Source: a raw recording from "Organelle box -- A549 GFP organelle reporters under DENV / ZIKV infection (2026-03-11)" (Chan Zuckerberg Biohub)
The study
Live A549 human lung adenocarcinoma cells, each well carrying one GFP-tagged organelle marker, were imaged in 3D every 6 h on a spinning-disk confocal in two uninfected replicate wells, a Dengue-virus-infected well and a Zika-virus-infected well. The collection allows organelles to be compared with and without infection.

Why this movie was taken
It is one field of uninfected control well B6, one of 17 control fields with this marker (wells A6 and B6); nobody chose it for what it shows. Left panel: GFP-tagged GOLGA2, a Golgi apparatus marker, as the archive's maximum projection, which may not span the cells' whole depth; gamma 0.7, fixed contrast, brightest parts can saturate. Right panel: label-free phase of the same field, one plane, reconstructed from brightfield. There is no nuclear, membrane or infection channel. Four frames, at 0, 6, 12 and 18 h after the first frame; 0.353 µm per pixel. Cells can move, divide or detach unseen between frames. Bleaching, drift and focus are uncorrected, and fields of one well may overlap.

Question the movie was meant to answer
In uninfected cells, what do the GOLGA2 signal and the cells in phase look like over 18 h, and does either change?

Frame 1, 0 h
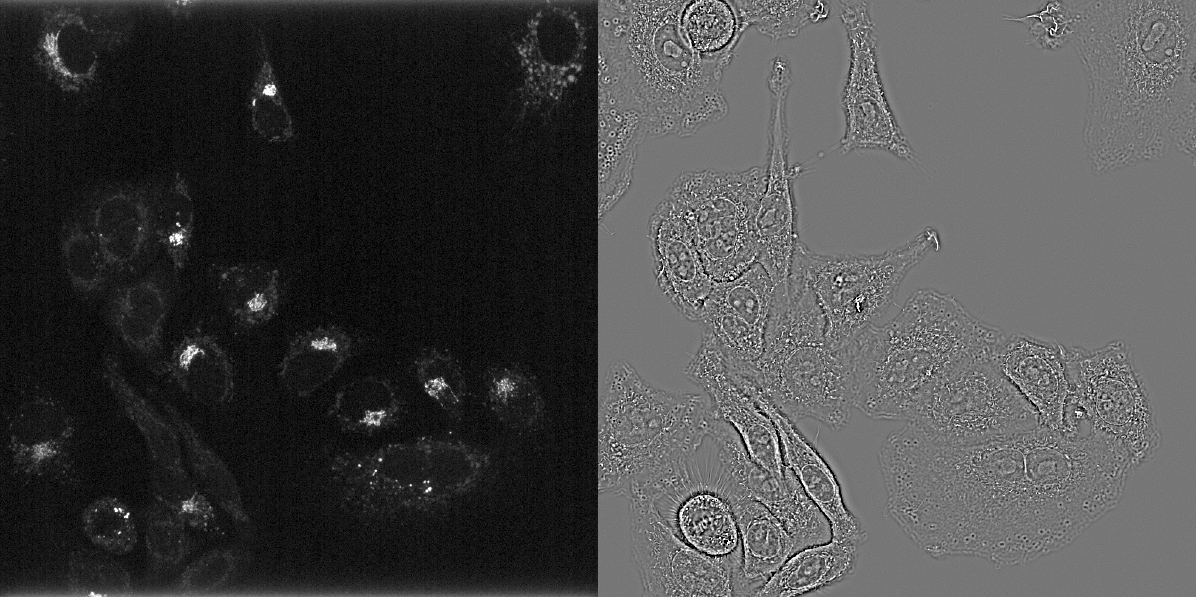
These are A549 lung epithelial cells, subconfluent and uninfected, carrying GFP on GOLGA2 (GM130), a matrix protein on the cytosolic face of the cis-Golgi. From other work, GOLGA2 helps tether vesicles arriving from the ER and link stacks into a ribbon, which dynein and microtubules gather near the centrosome. Flaviviruses exploit this secretory route to mature and leave the cell, so these controls show how much the Golgi varies without virus.

At the start, many cells hold one compact, convoluted GOLGA2 cluster against one side of the nucleus, as expected of an interphase ribbon. In the tapered cell near the top, it lies between the nucleus and the narrow extension, suggesting a polarised cell. The population is not uniform: the very large, flat cell, with two abutting nuclei in phase, has scattered puncta around its nuclear region; the large upper-right cell already spreads its Golgi around the nucleus as conspicuous round GOLGA2 bodies; and several cells in the left-hand cluster show only faint perinuclear signal. Weak tag expression or a Golgi outside the projected depth could explain the latter.

Two cells are rounded in phase. The lower one is probably in mitosis: radiating retraction fibres anchor it, its GOLGA2 is broken into separate patches around a dark centre, and a coarse band crosses that centre in phase, perhaps the chromosome plate. Without a DNA marker, detachment is not excluded. The upper one shows almost no GOLGA2 and no such band, so its state is unclear. Most others are spread and attached, with open substrate to move into.

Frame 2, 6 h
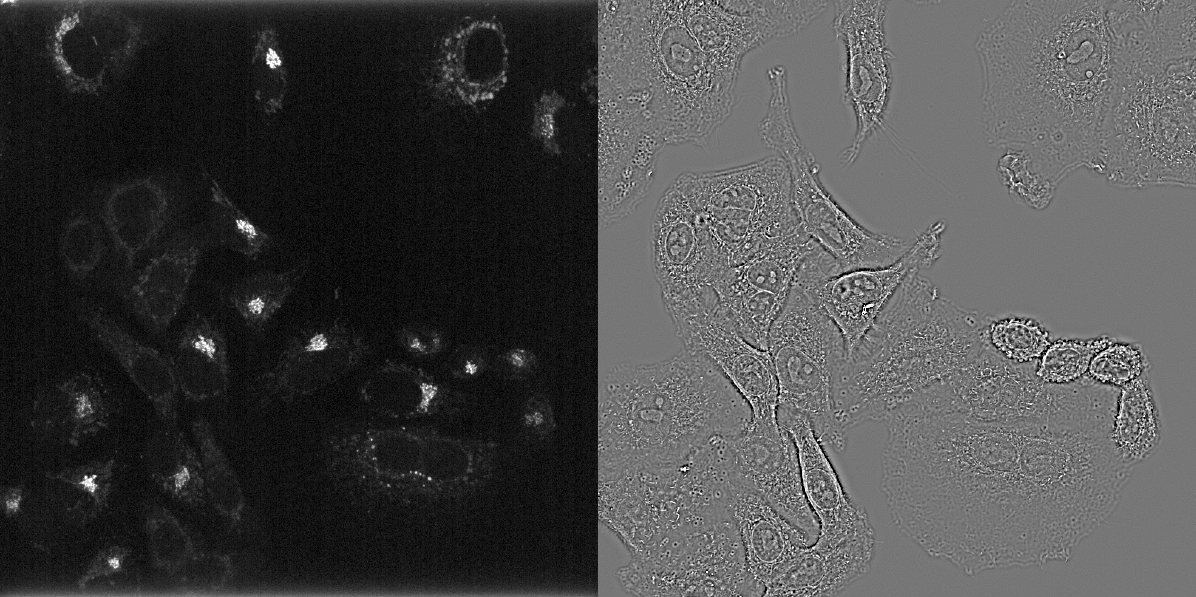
The population has probably divided during this interval. Where two spread cells lay beside the giant cell, four small, partly rounded cells now sit in a row, each with small GOLGA2 clusters, one of them in two patches. Two divisions fit best, though mitosis itself went unseen. In other mammalian cells, the Golgi disperses at mitosis, helped by GOLGA2 phosphorylation, then reassembles in each daughter; these clusters suggest reassembly is already under way.

The lower rounded cell, probably mitotic at 0 h, is gone, and spread cells with compact clusters occupy its area. They could be its daughters, but detachment and neighbours moving in remain possible. The upper rounded cell has also gone; a spread nucleus with faint GOLGA2 now lies in its place, so it probably respread, with or without dividing.

The tapered cell has advanced about 10 µm toward its Golgi side, leaving a narrow tail with probable retraction fibres, which supports the earlier idea of polarity. The giant cell keeps scattered puncta around its paired nuclei, and the large upper-right cell, now well inside the field, keeps its round GOLGA2 bodies. The left-hand cluster stays faint while neighbours remain bright, making persistently weak tag expression more likely than a momentary depth effect.

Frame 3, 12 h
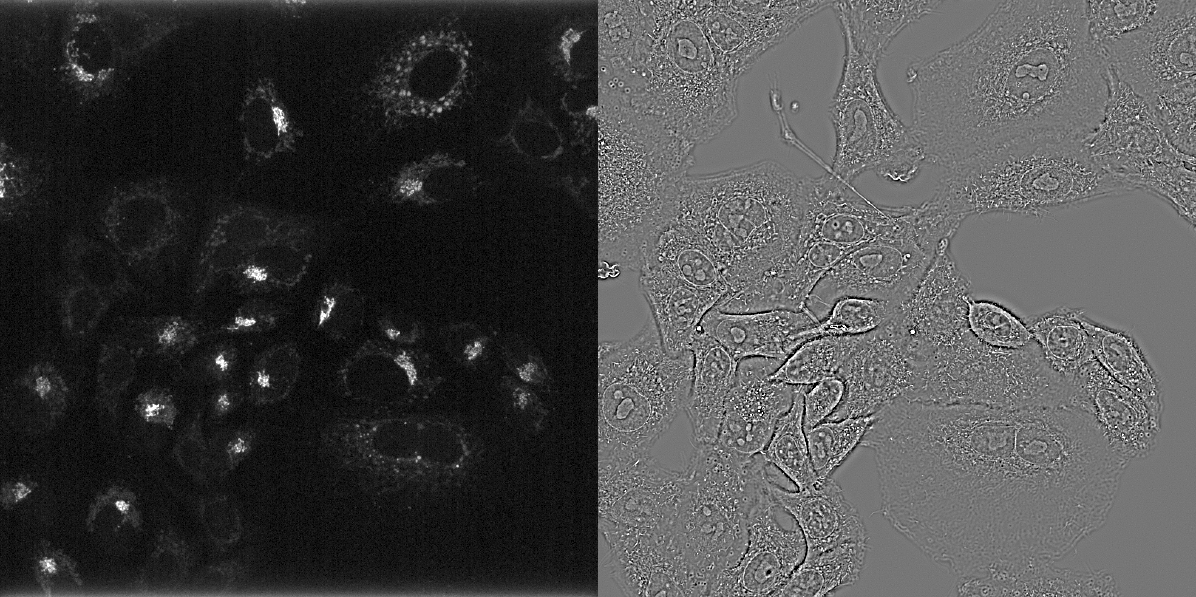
The sheet is filling in, and the cells are probably still dividing. In the central cluster, small, angular cells crowd where fewer, larger cells lay, and about nine compact GOLGA2 clusters now stand where there were four. New daughters fit best, though immigration could contribute. The four presumed daughters beside the giant cell have begun to flatten, showing clearer nuclei and keeping compact clusters, which supports post-mitotic respreading; the one at the inner end is still thick and spindle-shaped.

If it is the same cell, the tapered cell near the top has reversed: its body lies about 18 µm back, broader, with GOLGA2 beside the nucleus. Its earlier polarity was therefore transient. A cell below has withdrawn, leaving a thin strand to its old adhesion site, and neighbours are closing gaps.

The large upper-right cell has moved toward the tapered cell and still carries its round GOLGA2 bodies, now somewhat more numerous and brighter around the nucleus; they may be swollen or dispersed Golgi elements. With the giant cell's persistent puncta, this shows that a scattered Golgi alone does not indicate infection.

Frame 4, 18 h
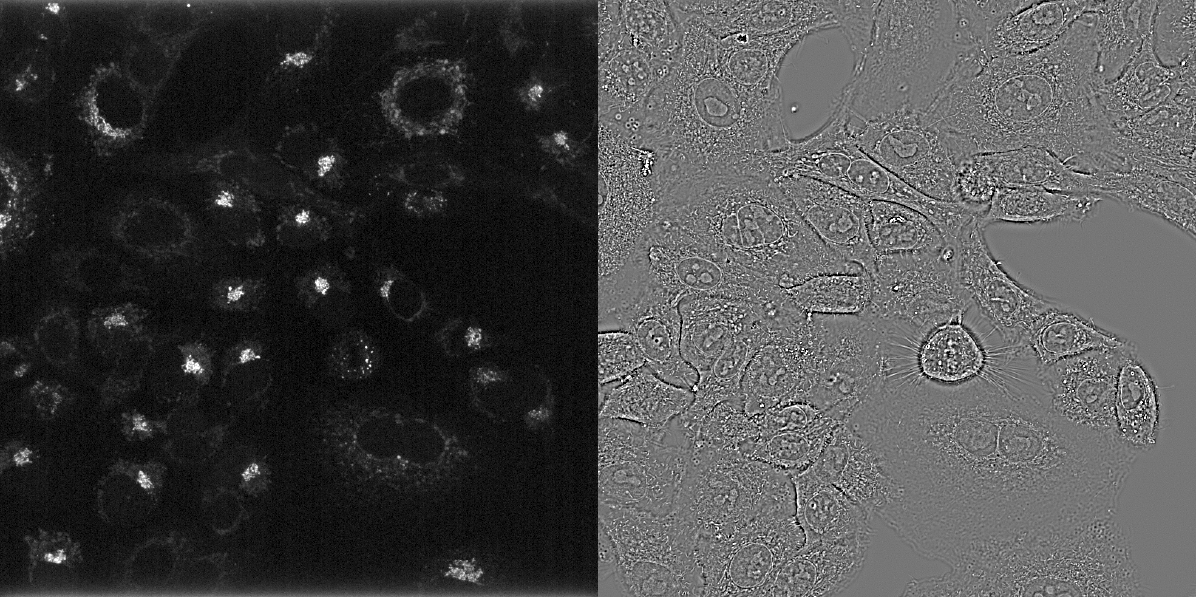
One cell above the giant cell has probably entered mitosis, with its Golgi taken apart much as in the lower rounded cell at 0 h. It has rounded up, still anchored by radiating retraction fibres, and its GOLGA2 is now discrete puncta around a dark centre, crossed in phase by a coarse band that may be the chromosome plate. A spread cell with a crescent-shaped Golgi lay there at 12 h and is its likely predecessor. In other mammalian cells, CDK1 phosphorylates GOLGA2, which helps importin-α keep the tether p115 off it and so promotes Golgi breakup (PMC6754406). Without a DNA marker, stage is a guess; detaching cells can also round up and leave fibres (PMC10165398), but the Golgi puncta and central band make mitosis likelier.

Neighbours have spread across much of the upper gap, leaving a small hole, and probable division has added to the crowding. The tapered cell has probably moved about 18 µm further into that space, its compact Golgi now on the leading side. Below the large upper-right cell, where a spread cell held a compact cluster at 12 h, two narrow cells now lie, one with scattered puncta and one faint; recent division or neighbours moving in could explain this. Most interphase cells keep compact clusters, while the weak cells on the left stay weak.

The large upper-right cell keeps some round GOLGA2 bodies, though fewer, within a finer perinuclear network. The giant cell remains binucleate and scattered. Across 18 h, Golgi form thus varied by cell and cycle state, without a field-wide shift.

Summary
GOLGA2 (GM130) marks the cis-Golgi, which in interphase A549 cells usually forms a compact ribbon beside the nucleus; other work shows that microtubules and dynein gather it there. At 0 h, many of these subconfluent cells carried such a cluster, while others had scattered or very weak signal, and one rounded cell anchored by retraction fibres already held dispersed GOLGA2 patches, consistent with mitosis. By 6 h it was gone, and four small cells had replaced two spread neighbours beside the giant cell, probably after two unseen divisions; each already held small Golgi clusters. These presumed daughters were flattening by 12 h, when more small cells with compact clusters had appeared centrally. Neighbours spread into open space, leaving only a small hole in the upper gap by 18 h, though the right-hand gap stayed open. Also at 18 h, a second rounded cell with retraction fibres held discrete GOLGA2 puncta, again consistent with mitotic Golgi disassembly. The large upper-right cell carried round GOLGA2 bodies in all four frames, most conspicuous at 12 h and fewer at 18 h.

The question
The movie answers this partly. In all four frames, most cells with clear signal hold a compact juxtanuclear Golgi, while a few large cells keep it spread around the nucleus and some remain faint. No field-wide shift in Golgi form is evident. Individual cells do change: puncta in rounded cells at 0 and 18 h, small clusters in presumed daughters at 6 h, and round bodies that vary in number in one large cell. In phase, the cells become more crowded and fill gaps, covering roughly 55% of the field at 0 h and 85% at 18 h, and bright Golgi clusters rise from about 11 to 21. Six-hour gaps hide divisions and make identities uncertain; projection depth, focus and bleaching prevent firm conclusions about GOLGA2 amount per cell. One field cannot represent all 17 controls or show an infection effect.

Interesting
1. The largest cells with clear signal have the most spread Golgi: the binucleate giant cell and the large upper cells on both sides. Extra centrosomes or polyploidy could divide the Golgi among several centres, or a flat shape could spread it. The association rests on few cells and is not a rule, since a large binucleate cell in another field of the same well keeps one compact Golgi. Staining DNA and centrosomes, and measuring ploidy against Golgi spread, would test it.

2. The round GOLGA2 bodies could be swollen cisternae, clustered vesicles or Golgi wrapped around other organelles. They persist in one cell for 18 h, so they are probably a lasting feature of that cell, though individual bodies cannot be followed across 6 h gaps. Frequent 3D imaging with trans-Golgi and lysosome markers, then electron microscopy, would distinguish these.

3. Two adjacent cells probably divided within the same 6 h, perhaps as sisters with similar cycle timing. Confidence is low, since coincidence or immigration remains possible. Lineage tracking every 10 minutes with a nuclear cell-cycle reporter would compare sisters with unrelated neighbours.

